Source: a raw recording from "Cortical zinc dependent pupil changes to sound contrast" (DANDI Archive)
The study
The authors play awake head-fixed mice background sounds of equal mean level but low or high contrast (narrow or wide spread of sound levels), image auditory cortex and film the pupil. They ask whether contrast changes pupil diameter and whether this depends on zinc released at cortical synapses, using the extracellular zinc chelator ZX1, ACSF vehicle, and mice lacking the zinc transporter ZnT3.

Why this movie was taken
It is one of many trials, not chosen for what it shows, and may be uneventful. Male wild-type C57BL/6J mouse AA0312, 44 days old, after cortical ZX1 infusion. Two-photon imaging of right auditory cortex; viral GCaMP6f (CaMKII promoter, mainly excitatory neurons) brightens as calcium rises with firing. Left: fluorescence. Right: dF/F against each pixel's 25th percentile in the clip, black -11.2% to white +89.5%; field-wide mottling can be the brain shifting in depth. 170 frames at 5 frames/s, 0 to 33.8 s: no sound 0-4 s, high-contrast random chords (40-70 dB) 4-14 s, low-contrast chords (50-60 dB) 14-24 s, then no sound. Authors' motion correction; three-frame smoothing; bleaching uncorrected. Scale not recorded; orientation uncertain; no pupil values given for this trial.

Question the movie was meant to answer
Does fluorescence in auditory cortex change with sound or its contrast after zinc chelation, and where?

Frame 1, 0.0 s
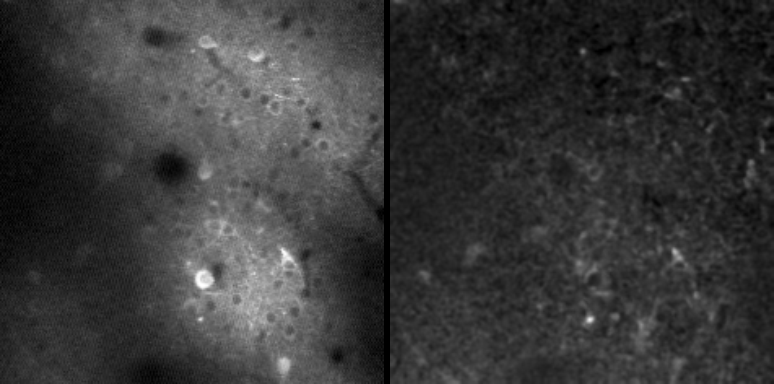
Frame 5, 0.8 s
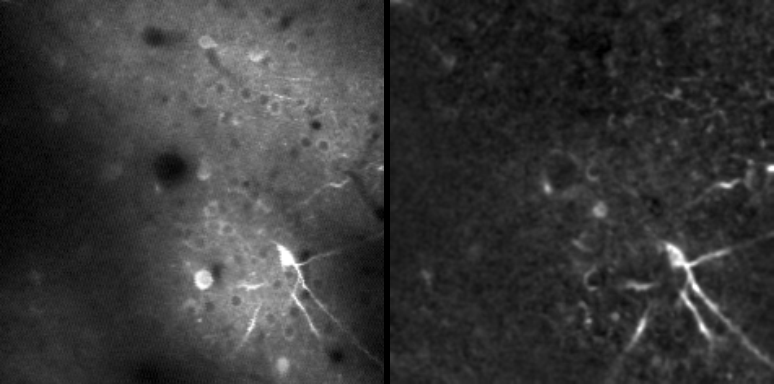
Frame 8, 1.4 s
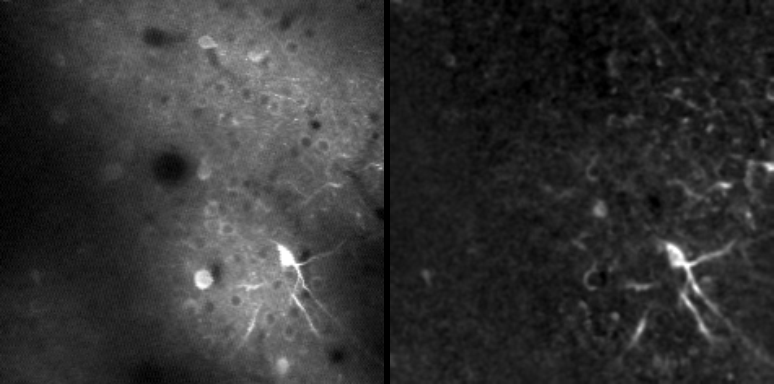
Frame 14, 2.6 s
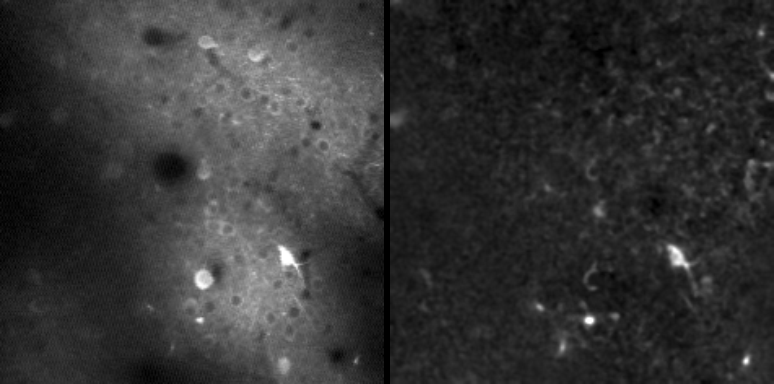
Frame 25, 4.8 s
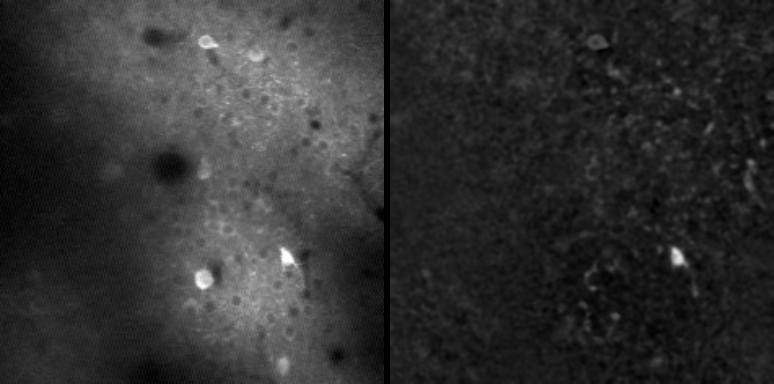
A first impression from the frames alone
Fast thin-process transients cluster in silence; slow somatic elevations cluster in sound. In the first 4 s of silence a full arbor, a small soma and several spots or short processes flash and clear within about 1-2 s. Across the 4-24 s sound, the frames and notes show almost only slow somatic elevations (upper vascular-track soma, mid-field soma, faint soma below the large void). Brief dendritic and single-cell events resume at about 23.8 s and recur through the final silence (26.4, 28.0, 29.0, 29.8, 33.0 s). Sound may suppress spontaneous bursts and dendritic events, perhaps through inhibition or desynchronisation, while a few cells build up calcium. This is one trial. Depth shifts, sparse frame sampling and chance could all produce the pattern.

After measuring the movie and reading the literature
Brief cortical flashes stop while sound plays
In one trial from one mouse, bright calcium flashes lasting a second or two appeared only before and after 20 seconds of background sound, while three cell bodies stayed bright during it; five other mice gave a weaker and mixed version, so an effect of sound itself is not established.

Three needed tests could not be run: sound-free trials, further trials of this mouse, and movement or pupil records for this trial. What follows shows timing in one trial, not cause.

In the opening silence a neuron and its arbor light up, followed by a short process, compact spots and a small soma. These fast events then stop. A full-frame detector finds 41 in 13.8 s of usable silence and 0 in 17.0 s of usable sound; about 11 separate episodes underlie the 41. At a lower threshold there are 81 in silence and 8 in sound. Pasted full-size events were recovered 32/32, but at 60% size all 12 dendrite/process insertions were missed; an earlier, cruder injection recovered only 7/30. So full-size events are absent; weaker dendritic events may not be. The plane matched between late silence and early sound (0.96). A plane shift at the contrast switch hides about 2.8 s. A later-only baseline gives equal activity in sound 1 and closing silence (41 and 44 px per frame), which counts against the pattern; the earlier-only baseline supports it (2 and 49).

Three somata rise after sound onset; the upper one falls after its end. Yet of 10 long elevations detected, 3 begin in clean sound, 3 around the shift and 4 in silence, and the arbor's own soma starts in silence and fades over about 10 s. The slow half of the observation is therefore narrow.

In five other mice complete quieting was seen in 0 of 5. Pooled event rates are lower in sound in 5 of 5 (p=0.0625; 0.031 with this movie), but on active pixels 4 of 5. After-sound exceeds sound in 4 of 5, before-sound in 3 of 5, neither significant across six. other4 flashes whole arbors in sound; other5 reverses after sound. A step at 24 s appears in main, other3 and other4, but in other4 it starts before the sound ends, and other6 has none.

The best guess is a known mixture of sustained, suppressed and offset cells sampled sparsely. The nearest opened paper, PMC2214813, describes such cells with brief tones in awake rat; PMC8673837 does so in mouse. What is left as new is a single example with long chords and dendritic calcium. Inhibition and desynchronisation were not measured. Chelated and unchelated movies both lean the same way, so nothing ties this to zinc. The record is silent on fast events; the source paper could not be read.

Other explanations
1. Chance clustering (about 0.30). For: about 11 episodes, one trial, chosen after viewing; 0 of 5 others as clean. Against: 0 of 41 full-threshold events in 17 s of sound; pooled rates lean the same way in 5 of 5.
2. Arousal, movement or elapsed time (about 0.20). For: no pupil or locomotion values for this trial; plane motion at the contrast switch (frames 70-77), also at about 14 s in other4 and other5; all movies share one schedule. Against: frame noise in main is low for most of the sound, which excludes large plane motion only.
3. Depth shift or detector/edge effects as main cause (about 0.05). For: late frames correlate only 0.78-0.87 with the frames 31-60 segments; opening frames lack an earlier baseline; the later-only baseline removes the sound 1 versus closing difference. Against: last silent and first sound segments correlate 0.96; the events are visible by eye; full-size pasted events recovered 32/32.
4. Sound-offset response as a component. For: activity peaks at frames 121-123 in main, other3 and other4 (other2 too, followed by plane motion). Against: other6 has no such peak, other5's at frame 124 coincides with motion, other4's rise precedes sound end, and it cannot explain the opening silence.
5. Zinc chelation: cannot tell. Main, other2 and other3 are after ZX1; other4, other5 and other6 are before any infusion. other6 (unchelated) resembles main more than the two other ZX1 movies do.

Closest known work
Nearest, passages opened: PMC2214813, cell-attached recording in awake rat auditory cortex: some neurons fire through tones, some have background suppressed, some fire at the end. Same: mixture of sustained, suppressed and off types in a sparse population. Differs: spikes and brief tones. Left as new: one example, at the level of dendritic and small-profile calcium, over 20 s of chords.
PMC8673837 (passages opened): awake mouse; onset, sustained, suppressed and offset groups, offset responses to white noise. Differs: short sounds, millisecond windows.
PMC13399537 (passages opened): continuous background noise suppresses tone responses of L2/3 neurons under two-photon imaging; spontaneous-rate change explicitly left open. Differs: evoked tuning.
PMC5876454 (passages opened): ZX1 lowers sound responses of CaMKII-GCaMP6f principal cells in awake A1. Differs: no fast-event rate in silence versus sound in the passages read.
PMC10514716 (passages opened): ZX1 reduces AMPA EPSCs; not this phenomenon.
PMC4226155 (opened): noise in rat A1; the passage returned gave only Methods and a model figure.
PMC13725235 and PMC6737089: abstracts only.

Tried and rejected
- First injection test: 7/30 recovered at full size, 0/30 at half. Its templates were crude (edge-frame baseline, unmasked noise), but the cause of failure was not traced; a check used cleaned templates taken from the detector's own output, an easier test. A check gave no output.
- First soma traces used coordinates offset by the sheet header; upper, mid, faint and arbor traces are wrong and replaced by a check. Its plane correlations stand.
- Frames 71-78 as fast events: rejected as plane motion.
- Slow-soma clustering elsewhere: long elevations start in sound and silence, and other5 drifts.
- Could processing make the pattern? Three-frame smoothing blurs timing by about one frame and weakens the briefest events equally in all epochs. The right panel's whole-clip baseline was not used for counts. Display clipping flattens the upper soma. The clip is one whole trial, so trial choice and start/end edges remain the main selection risk.

